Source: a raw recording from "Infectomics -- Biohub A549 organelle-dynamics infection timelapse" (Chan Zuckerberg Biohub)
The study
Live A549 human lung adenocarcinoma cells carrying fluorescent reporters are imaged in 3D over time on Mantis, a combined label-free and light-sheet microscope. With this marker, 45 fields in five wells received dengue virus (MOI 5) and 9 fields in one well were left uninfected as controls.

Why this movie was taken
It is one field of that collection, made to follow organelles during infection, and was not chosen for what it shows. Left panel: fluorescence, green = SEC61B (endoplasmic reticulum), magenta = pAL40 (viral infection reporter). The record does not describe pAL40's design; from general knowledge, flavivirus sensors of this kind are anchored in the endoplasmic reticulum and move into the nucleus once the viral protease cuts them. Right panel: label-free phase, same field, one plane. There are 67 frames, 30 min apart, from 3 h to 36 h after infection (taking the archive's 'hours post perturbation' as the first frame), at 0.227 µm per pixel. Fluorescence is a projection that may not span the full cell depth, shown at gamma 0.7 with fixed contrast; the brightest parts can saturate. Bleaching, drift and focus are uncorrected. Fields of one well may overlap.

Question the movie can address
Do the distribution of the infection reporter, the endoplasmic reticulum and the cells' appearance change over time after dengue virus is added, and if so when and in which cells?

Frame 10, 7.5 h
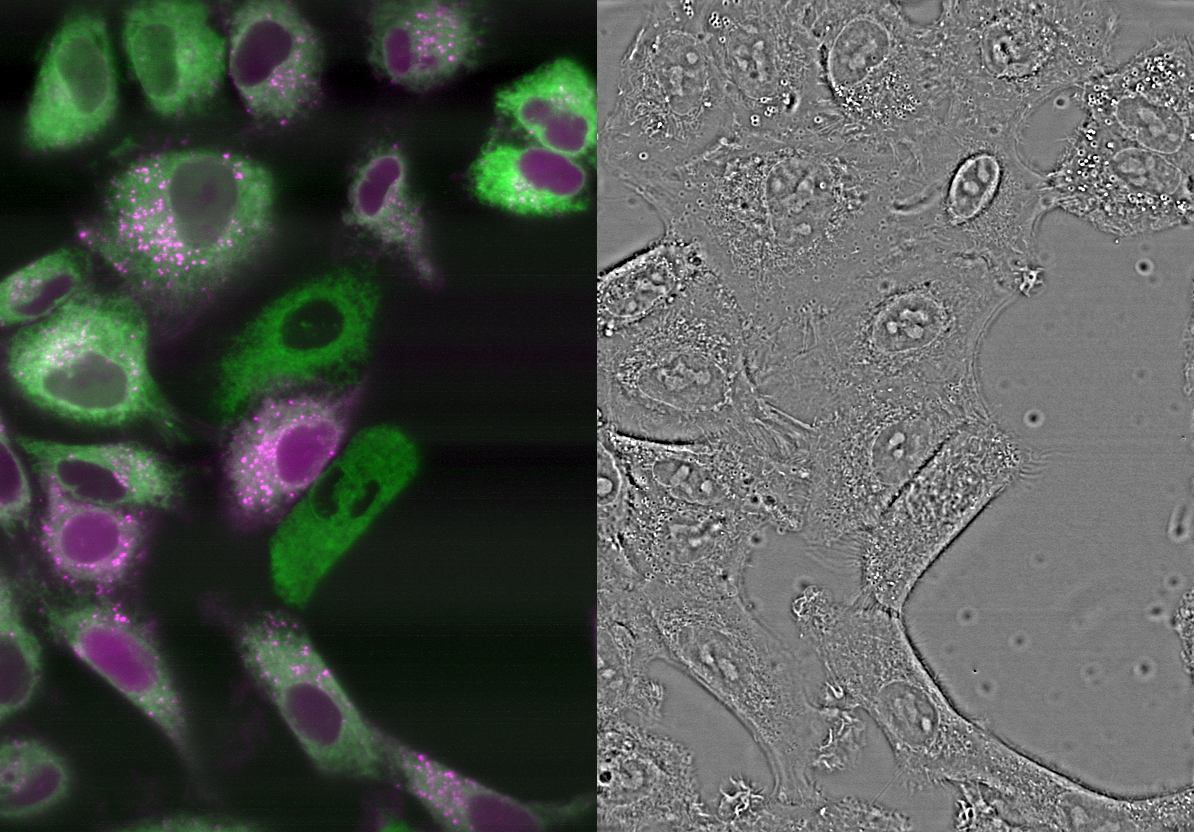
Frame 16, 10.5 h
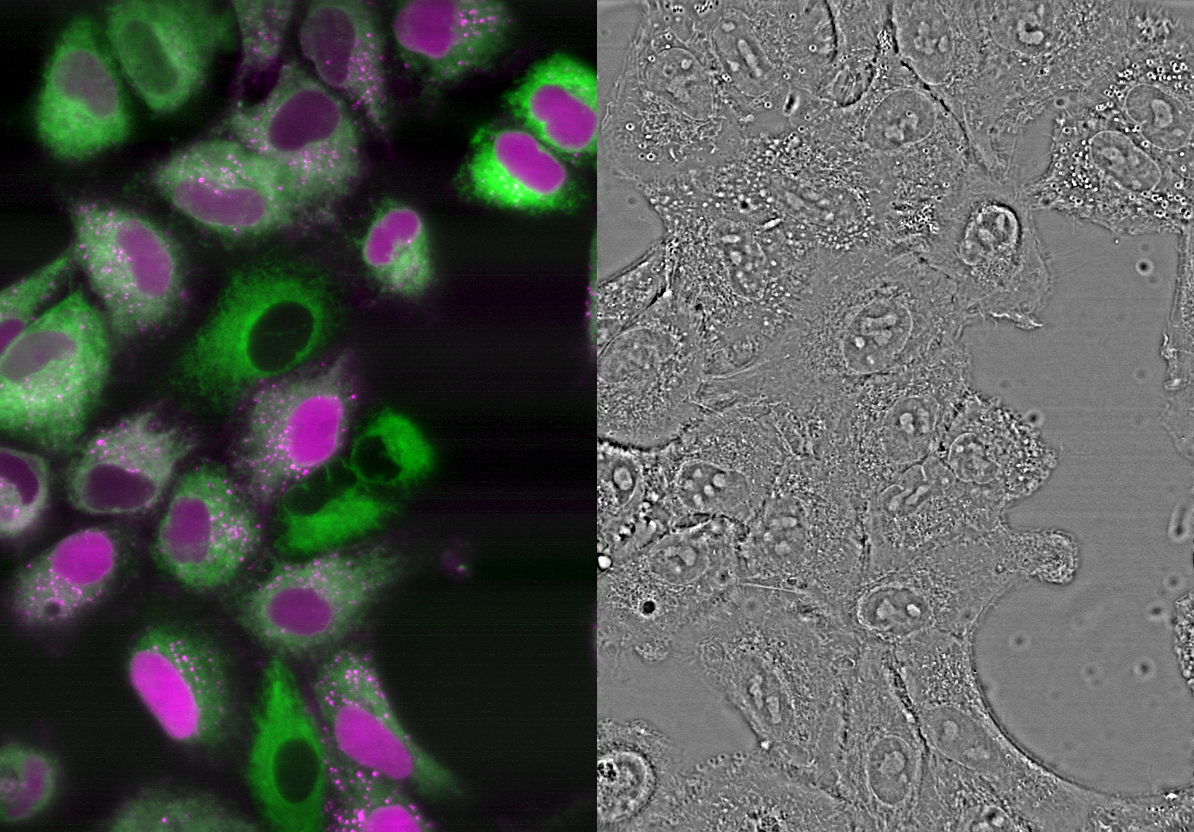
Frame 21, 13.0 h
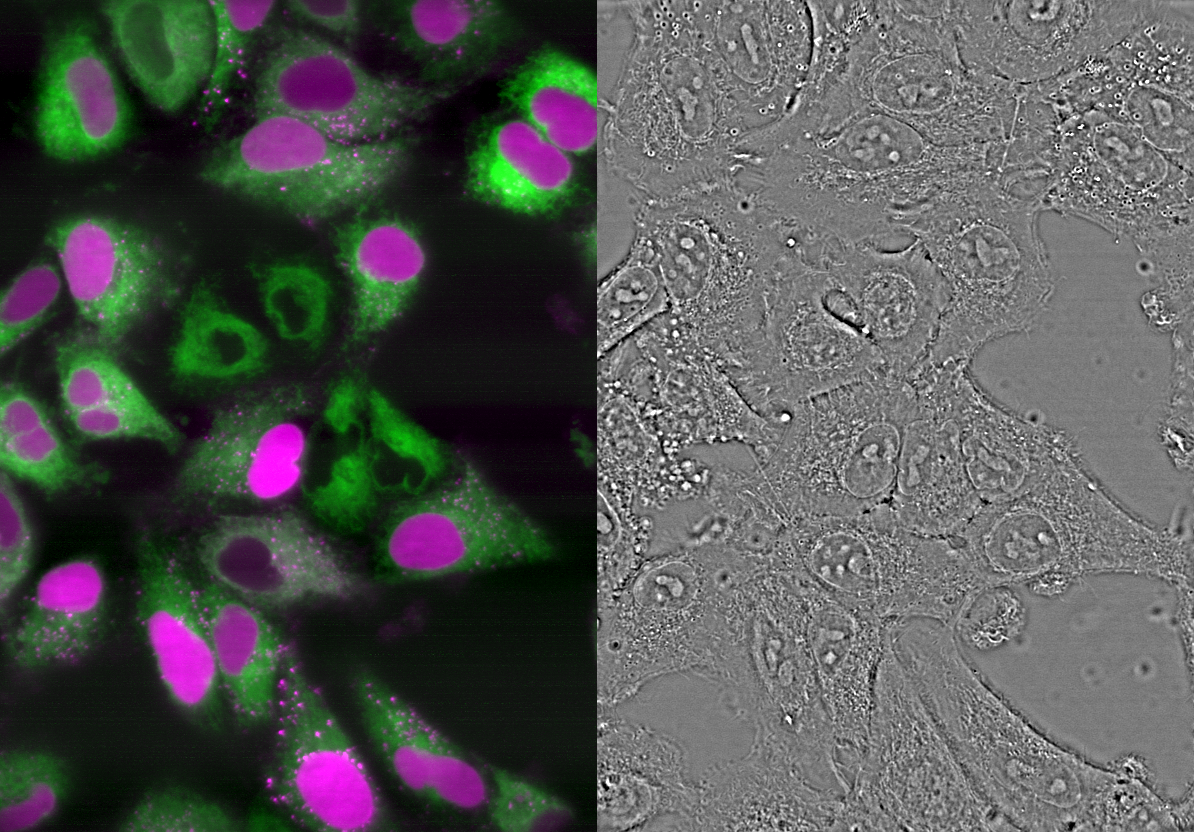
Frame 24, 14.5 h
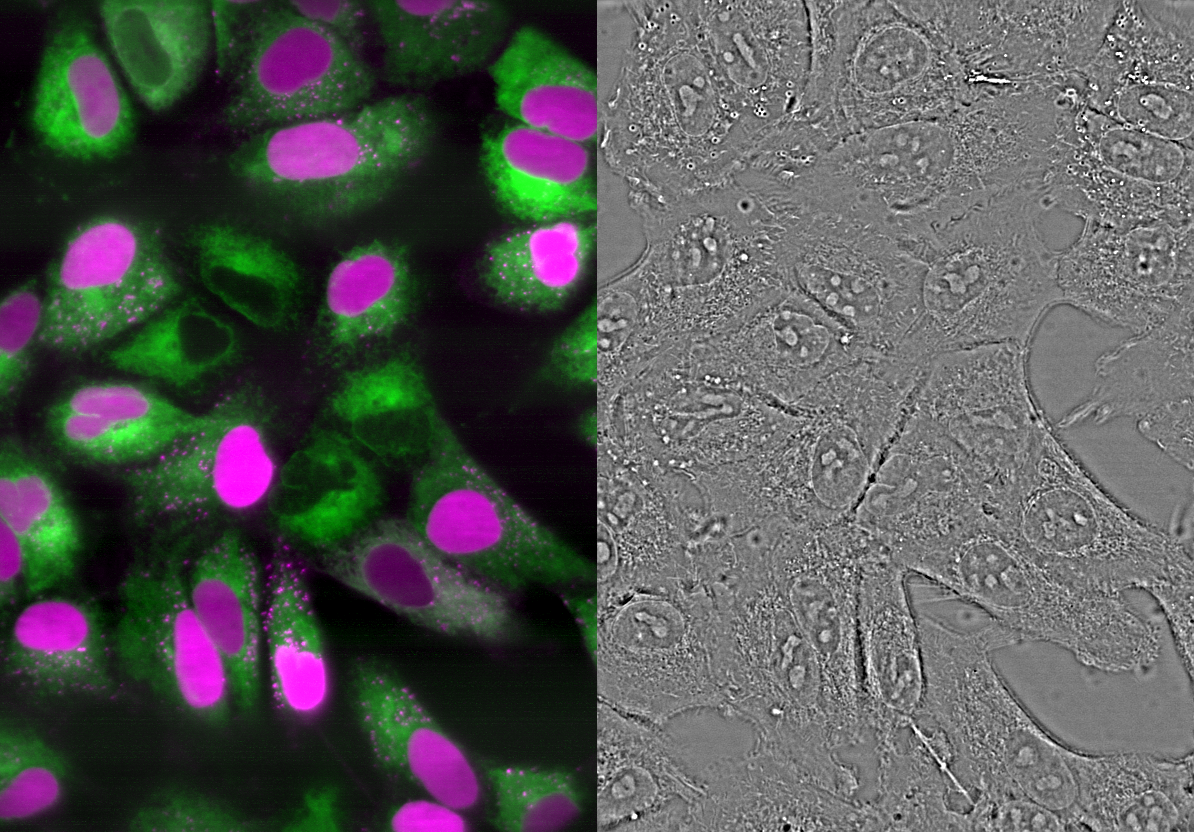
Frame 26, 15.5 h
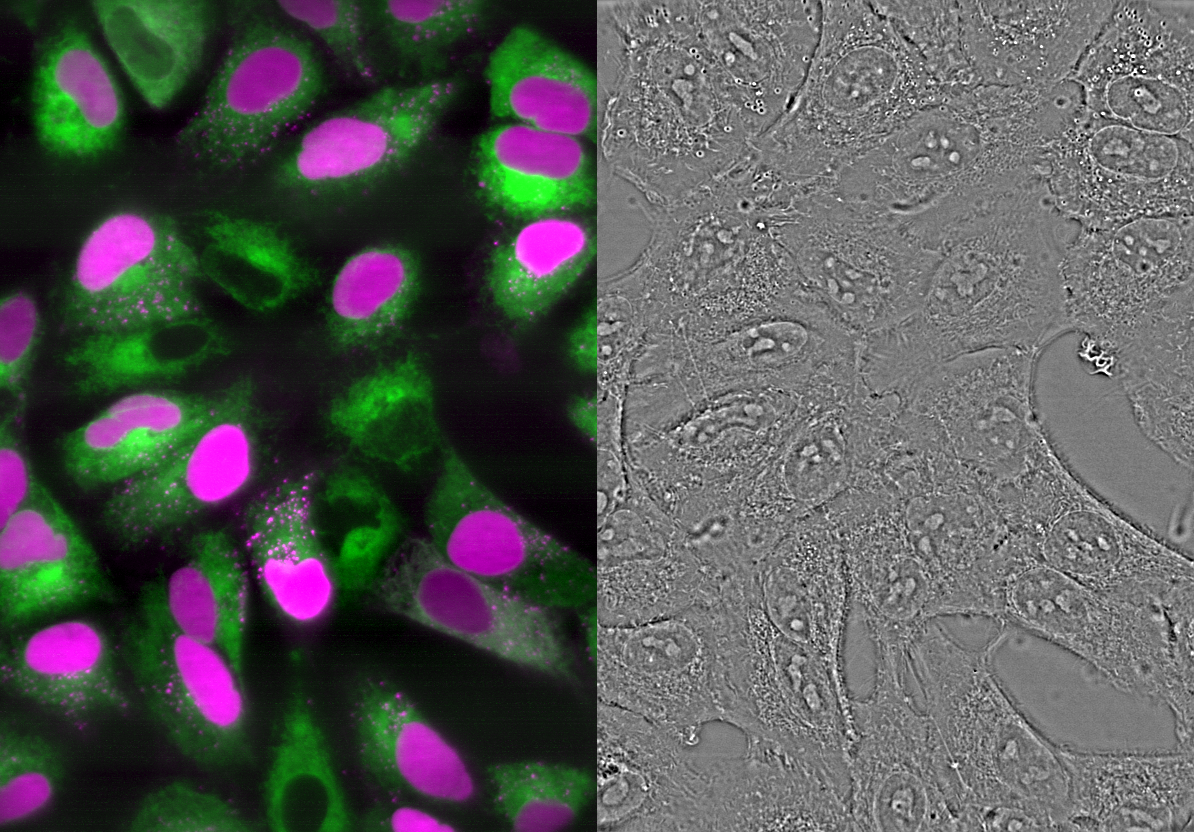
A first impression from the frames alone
Sister cells born after virus addition give opposite reporter outcomes for 30 h. Seen: the round upper-left cell is replaced at 4 h by two similar cells with comparable weak nuclear haze. From about 10 h one nucleus fills with pAL40 and stays filled, with ER packed beside it. The other never brightens; it is the topmost cell, which rounds at 28.5-29 h, probably divides, and survives. Inference: if both inherited the same sensor, the silent sister lacked viral protease rather than sensor. That would weaken my summary's claim that dark nuclei are uninformative, at least here. The division fell within hours of virus addition, so one daughter may have inherited the productive virus, or later entry or innate control may have differed. The silent sister's late rounding, after reporter-positive division stopped, fits an uninfected cell.

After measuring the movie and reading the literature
Sister cells can disagree about dengue infection
In 2 of 10 sister-cell pairs that I followed after dengue virus was added, each in a different well, the infection sensor moved into the nucleus of one sister while the other kept it on its internal membranes until filming ended at 36 h; why the sisters differed was not tested.

Not tested, and not testable here: whether the silent sister held virus, and why it differed. There is no antigen, viral RNA or interferon readout, and too few pairs to compare sisters with unrelated cells.

What is seen is clear. A cell in the upper left of this dengue-infected field rounds up at 3.5 h and is two cells at 4 h. The daughters start with the same amount of sensor: cytoplasmic red 44.6 and 51.8, nuclear/cytoplasmic ratio 0.23 and 0.20. It is real sensor: green-only cells show a red-on-green slope at least ten times lower. At 7.5 h they are still alike. In the lower-left sister the nucleus overtakes the cytoplasm between 9.5 and 10.5 h, and the ER is almost emptied by 15.5 h. In the upper sister the nucleus stays dark to 36 h while sensor remains on the ER and nuclear rim. So the dark sister does not lack sensor, which answers the first reader's main worry.

A second pair in well A4, born at 9.5 h with 35.5 and 32.6 units of cytoplasmic sensor, also splits: one turns on between 16.5 and 18.5 h, the other keeps a ratio of 0.38-0.60. That makes 2 of 10 followed pairs, not a rate, because the first was chosen for its discordance. The other 8 turned on in both members, five of them firmly, with usable gaps of about 1 to 5 h, or 6.5 h in a less certain pair. No nucleus filled in the one uninfected movie, by eye.

The display did not make this. Both sisters sit in the same projected frames, the silent nucleus is a dark hole inside a labelled rim, and gamma was inverted before measuring. A partial-depth projection limits absolute amounts, the top edge clips the silent cell for part of the film, and filming ends at 36 h, so a later response is unseen.

Against the reading: the silent sister's cytoplasmic red/green slips from 0.33 to 0.22, which could be bleaching or weak cleavage; the A4 responder held more sensor than its sister for some hours before turning on; and silent sensor-bearing cells occur outside these pairs. One of the reader's supports fails, because reporter-filled cells also divide, and the silent cell's own mitosis ended in a bilobed or double nucleus.

The nearest opened paper, PMC4697809, already shows random cell-to-cell dengue control in A549 cells; PMC9640912 shows the readout. What is left as new is two examples in newborn sisters matched for sensor. Chance entry or failed start, interferon, long delay and unequal inheritance all remain open. End-point antigen staining and pooled sister pairs from all 45 infected fields would decide.

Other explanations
1. Silent sister lacks sensor: refuted for both pairs; equal red at birth and reticular red at 36 h. <3%.
2. Not sisters: one cell, one mitosis, two adjacent daughters in consecutive frames in both channels. About 3%; similarly unlikely for the second pair.
3. Focus, projection, edge cropping or bleaching: the silent nucleus shows as a dark hole with a labelled rim in the same frames as its bright sister. <3% for the split; the small red/green drift could be bleaching.
4. Merely late, or infected below detection: cannot be excluded. Usable gaps in pairs that both turned on are about 1 to 5 h, and 6.5 h in pair C, whose sisterhood is less certain; the main gap would be >25 h. About 15%.
5. Interferon or other innate protection: A549 cells are interferon-competent and control of dengue in them is stochastic; untested. About 30% as the cause.
6. Unequal inheritance of virus or genomes at division: fits the timing, but 8 of 10 pairs do not separate this way and no virus is seen. About 10%.
7. Separate chance entry, or abortive start after birth: about 40% as the cause.
8. A non-cleavable sensor in one sister: both share one source and distribution. About 3%.
The reader's argument that late division marks an uninfected cell fails: magenta-filled cells also enter mitosis (main movie 20 and 24.5 h, a check and contact sheets).

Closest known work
Nearest: PMC4697809 (opened, keyword passages). Live single-cell imaging of a reporter dengue virus and interferon-response reporters in A549 cells; control is highly heterogeneous and stochastic, and about 5% of cells do not respond even to the highest interferon dose. Same: cell line, virus species, single-cell timing. Differs: reporter virus, MOI 0.1-0.2 in the main movies; the passages showed no sister comparison (whole paper not read). What is left as new is only that two newborn sisters with matched sensor level can end differently.
PMC9640912 (opened, keyword passages): ER-to-nucleus dengue-protease reporter with ER marker in U2OS cells; infected nuclei fill, mock do not, timing measured per cell. Same: readout. Differs: transfected cells, 20-24 h; 'sister', 'daughter' and 'mitosis' returned no lineage passage.
PMC3265471 (not opened): stochastic interferon-beta expression in Sendai-infected mouse cells.
PMC4673863 (not opened): large cell-to-cell variability in influenza infection.
Searches on sister cells, flavivirus and division, and cargo partition at mitosis found no dengue sister-cell study; open-access titles and abstracts only.

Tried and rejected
First script failed on a missing module. Rejected: sensor loss in the silent sister; green bleed-through.
Seven pairs (A, B, C, I, K, F, G) were measured with hand-placed seeds and threshold ratio >1.2; pair D by eye only, both on at about 10 h. Weak points: B's raw onsets 9.0/7.0 h are single crossings, sustained at about 12/10 h; K upper's 8.5 h is a false crossing, sustained at about 19.5 h; K lower reached only 1.3 before it was lost; G lower's 6.5 h is untrustworthy and its nucleus stayed dim; pair C's sisterhood is less certain. Firm pairs with both members on are therefore A, B, D, F and I.
In A4 the silent nucleus briefly read 0.85 at birth, with its nucleus still re-forming. The A4 responder's nuclear red fell 70 to 36 late, so bleaching or dilution is present.
Another grey cell at the left edge of the B3 movie also keeps dark nuclei for many hours (by eye), so silence is not confined to newborn sisters.
Not done: formal sister v unrelated-pair test (too few pairs); measured uninfected baseline; completion of the silent cell's late mitosis.

